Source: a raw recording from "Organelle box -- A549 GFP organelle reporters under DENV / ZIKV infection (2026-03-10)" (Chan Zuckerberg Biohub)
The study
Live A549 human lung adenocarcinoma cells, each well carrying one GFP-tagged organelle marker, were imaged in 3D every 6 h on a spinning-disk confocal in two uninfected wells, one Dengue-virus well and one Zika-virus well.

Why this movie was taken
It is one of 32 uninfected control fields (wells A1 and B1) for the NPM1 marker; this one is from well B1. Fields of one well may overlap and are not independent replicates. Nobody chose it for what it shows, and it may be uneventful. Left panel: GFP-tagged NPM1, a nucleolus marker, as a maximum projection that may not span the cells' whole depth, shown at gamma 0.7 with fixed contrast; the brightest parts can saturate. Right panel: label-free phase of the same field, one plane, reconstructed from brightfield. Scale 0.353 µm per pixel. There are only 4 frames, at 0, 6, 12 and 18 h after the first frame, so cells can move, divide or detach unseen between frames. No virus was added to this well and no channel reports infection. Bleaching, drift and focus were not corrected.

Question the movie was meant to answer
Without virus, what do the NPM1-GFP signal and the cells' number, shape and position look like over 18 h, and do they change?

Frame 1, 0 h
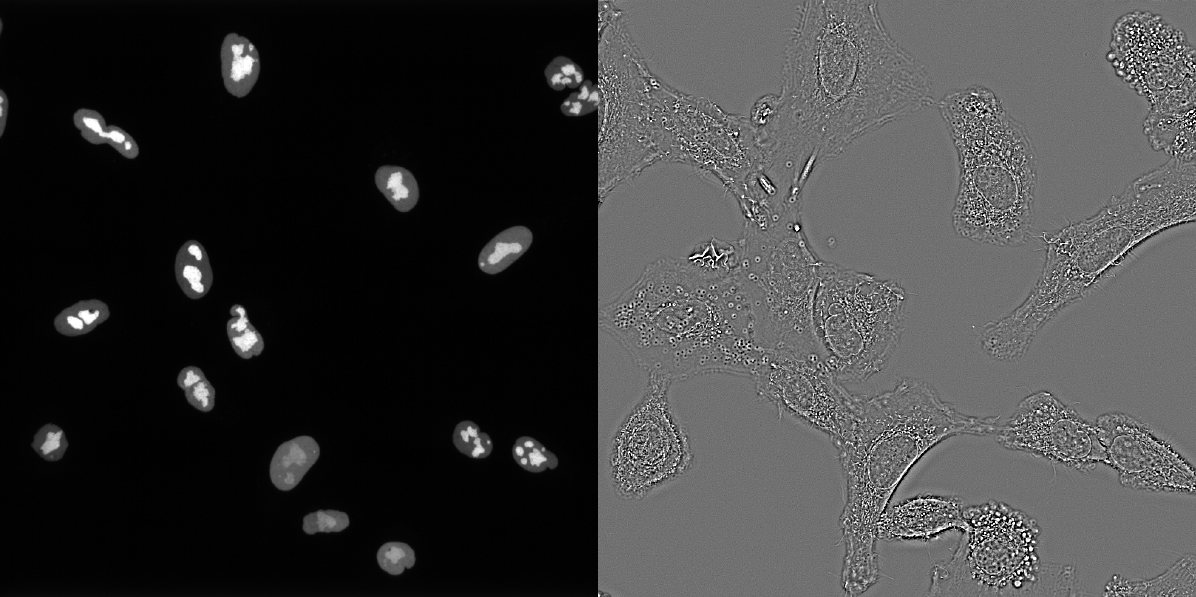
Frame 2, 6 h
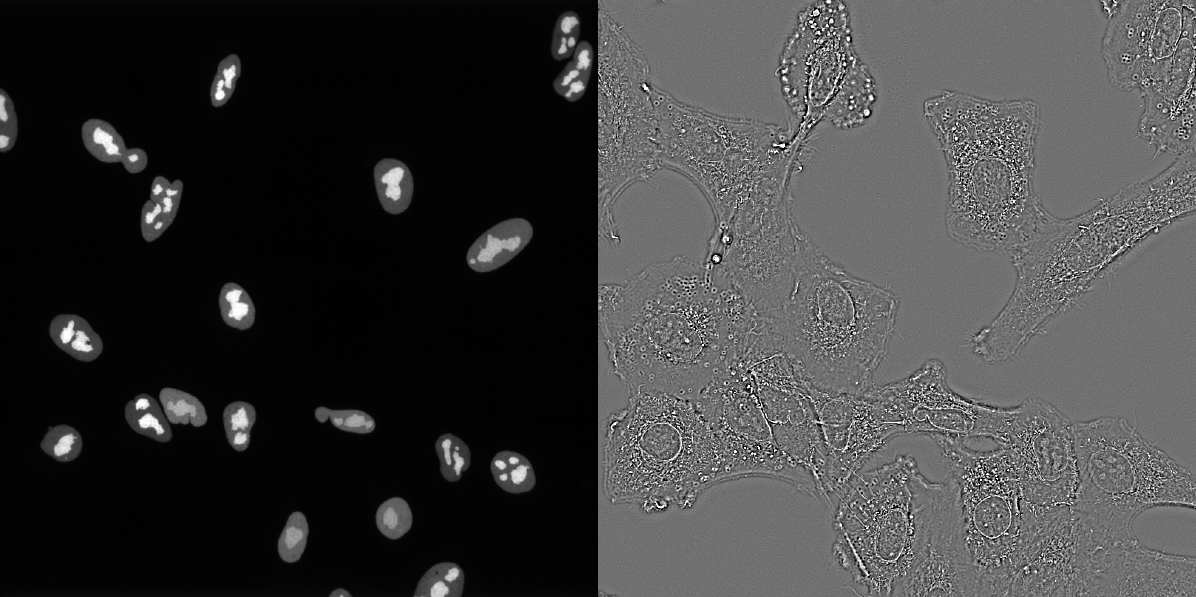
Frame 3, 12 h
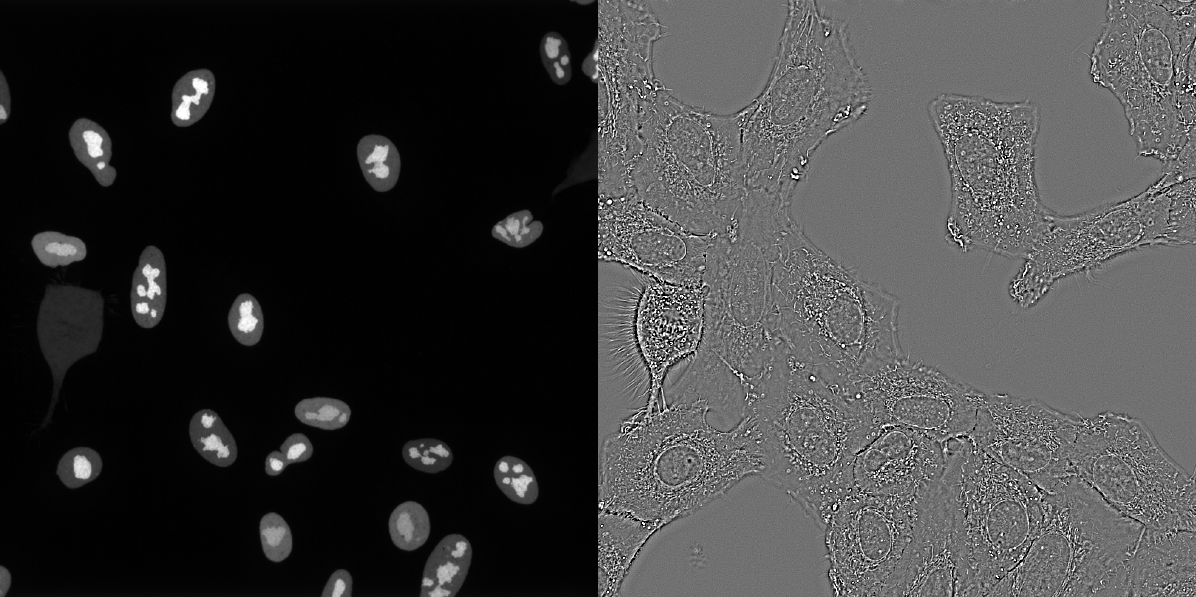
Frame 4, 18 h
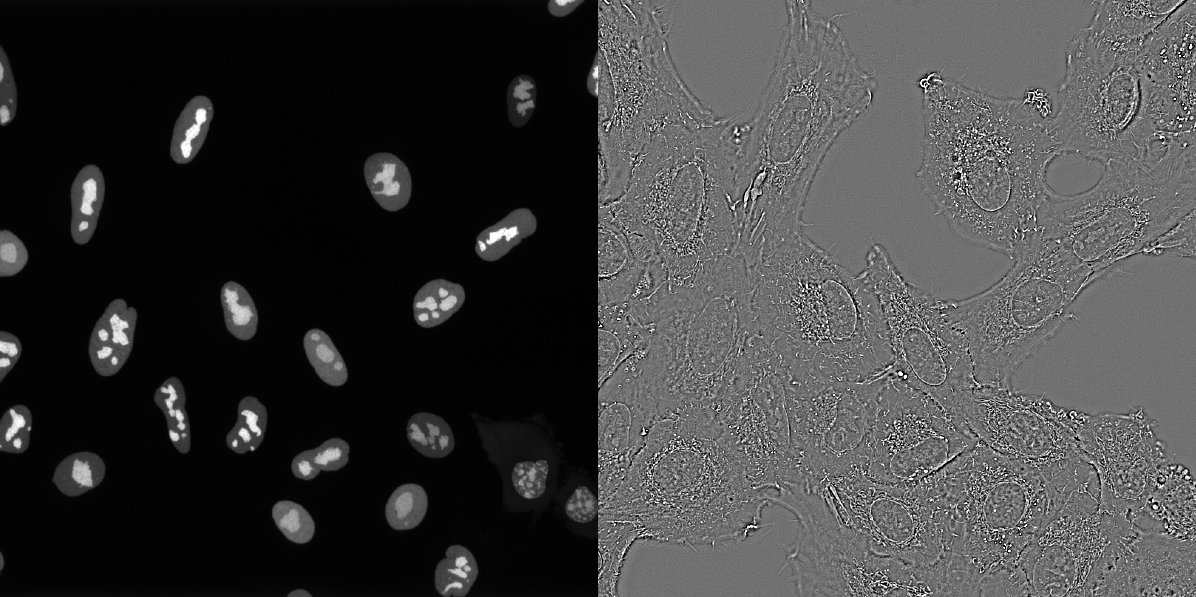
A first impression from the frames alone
Low nucleolar partitioning of NPM1 looks like a stable, possibly inherited cell state that runs in pairs. Frames: a pair of nuclei with bright nucleoplasm and faint, smooth, often single or rounded nucleoli keeps nearly the same place at all four times. One larger nucleus of the same kind at 0 h is replaced by two smaller ones at 6 h; two such nuclei remain at 12 and 18 h, farther apart. Strongly enriched neighbours stay enriched, and no tracked nucleus clearly switches class. Known: NPM1 nucleolar enrichment depends on rRNA synthesis and on binding regions including its C-terminus. Inference: a state lasting 18 h or more and seen in sister-like pairs argues against brief stress or cell-cycle phase. It suggests a heritable difference, either biological (low rRNA output) or in the reporter line (different tagged-allele dosage, or a tagged protein that binds nucleoli poorly). The second would matter for every comparison using this marker.

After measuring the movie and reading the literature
Two lasting cell classes in an NPM1 reporter
In six movies of one reporter line, 78 of 373 measured nuclei hold glowing NPM1 only weakly in the nucleolus; they form a separate class that tracked cells usually kept between frames, and a few divisions suggest it is inherited, but whether a mixed engineered line or real nucleolar biology causes it is untested.

What is untested comes first: no genotype, construct description, antibody, second nucleolar marker or dense tracking is available, so the cause of the following pattern is not shown.

NPM1 normally gathers in nucleoli. In this A549 reporter field 3, 4, 4 and 4 nuclei at the four times have a bright nucleoplasm and faint, smooth nucleoli, with nucleolus/nucleoplasm ratios of 1.5-2.0 against mostly 3-6.5 elsewhere. All five other movies opened have the same class: 78 weak, 284 strong and 11 ambiguous of 373 nucleus measurements, which repeat the same cells over time. Two classes fit far better than one (BIC 111 vs 408), although 9 nuclei lie between 2.0 and 2.8. Total GFP is equal, so the protein is moved, not missing. Clipping shrinks the effect; the maximum projection could shift ratios but does not readily make two classes.

The class usually lasts. Of 188 automatic links, 36 are weak-weak, 140 strong-strong, 8 switch and 4 involve intermediates. I judged seven switches to be mislinks or dividing cells, unblinded; one B1_12 case could be a real switch or a mixed pair. Inheritance is suggestive: 5 of 6 candidate divisions gave two weak cells, but only two pairs were seen dividing, one with an unclassifiable daughter, and candidates were chosen near weak nuclei. One bright family kept brightness and class together. Pairing is strong pooled (45 vs 19.9) but absent in this movie after 0 h.

The best inference, about 60%, is a reporter line mixing cells whose tagged NPM1 binds nucleoli differently. Near-proportional nucleolar and nucleoplasmic signal supports a fixed partition and survives a selection control. Published C-terminally altered NPM1 is nucleoplasmic, and tagging products are often imprecise. But one measurement went against a simple label difference: nucleoli in weak nuclei also have lower phase contrast, 4.87 vs 7.50 to 2.74 vs 6.41 depending on rim exclusion, and are smaller and rounder. My earlier claim that they were nearly unchanged is withdrawn. A heritable biological difference, or an altered NPM1 that itself weakens nucleoli, therefore remains open.

So the observation is confirmed, persistence is supported, inheritance is suggestive, and the reader's two causes cannot be separated. For this archive the practical point holds within the six movies opened: roughly a fifth of nuclei should be classified apart before viral effects on NPM1 enrichment are compared, since a changed share would resemble nucleolar stress. The nearest opened paper is PMC5707013; what is left as new is only the description of these classes here.

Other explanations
1. Heritable biological difference with normally behaving reporter (A549 subclone, low rRNA output, modified NPM1): about 28%. For: persistence, weaker phase contrast, smaller rounder nucleoli. Against: near-constant partition within the class, few intermediates, brightness co-inherited in 1 family. Not excluded.
2. Tag dosage or saturation of nucleolar sites by total NPM1: about 7%. Against: equal total GFP, lower absolute nucleolar GFP, ratio kept in the 1 brighter family. Untagged NPM1 unseen.
3. Cell cycle or brief stress: about 4% as the cause of the class, but it does add some counts. For: mitotic, early-G1 and prophase nuclei read low; B1_12 event unresolved. Against: weak-weak in 36 of 44 links starting or ending weak with no intermediate. A just-divided A1_4 pair (2.07) becomes strong by 6 h, so the method can see switching.
4. Imaging artefact: about 1%. Neighbours in the same frame differ; clipping shrinks the effect. The maximum projection can lift nucleoplasm over thin nucleoli and change the ratio, and full-depth stacks were unavailable, but it does not readily give two classes with equal summed GFP. Projection, height or focus could account for part of the phase and shape differences.
5. Virus: not needed; class is present in uninfected wells at the first frame.

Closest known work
Nearest opened: PMC5707013 (passages): eGFP-NPM1 R2, lacking exons 11-12, is nucleoplasmic in HEK293 while wild-type is nucleolar. Same: altered NPM1 loses nucleolar enrichment. Differs: transfected known variants; no lineages or mixed line.
PMC4786410 (opened, passages): nucleolar entry needs both the oligomerization and nucleic-acid-binding domains in knockout cells; earlier nucleolar signal of truncations may reflect mixed oligomers. A route to an intermediate ratio, but mCherry-N240 was undetectable there and non-nucleolar mutants are short-lived, which sits badly with our equal total GFP.
PMC12075812 (opened, passages): CRISPR tagging yields imprecise products, yet most positive cells localize as expected. RPE1, other genes.
PMC11037917 (opened, passages): split-mNeonGreen lines; mixed expression of the large fragment. Brightness, not partition.
PMC13663732 (opened, passages): phosphorylated NPM1 mainly nucleoplasmic in U2OS; a pool within cells.
PMC5133708 (abstract only): stress releases NPM1.
PMC6265330, PMC5827731 (abstracts only): NPM1 phase separation.
Left as new: two persisting nucleolar-partition classes in this one archive line, with a non-GFP nucleolar difference; not found described in ten searches.

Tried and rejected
Dim expression: total GFP equal. Saturation: acts against the gap. One continuous distribution: BIC worse. Proportionality as a selection artefact: tested with a shuffled null, rejected. 'Nucleoli unchanged in phase' (my first reading): rejected by erosion and rotated-mask controls. Pairing in the main movie after 0 h: not supported. 'All eight switches explained': narrowed; one B1_12 case is unresolved. Not done: other 29 uninfected fields, other markers, blind tracking, 3D stacks, genotype.

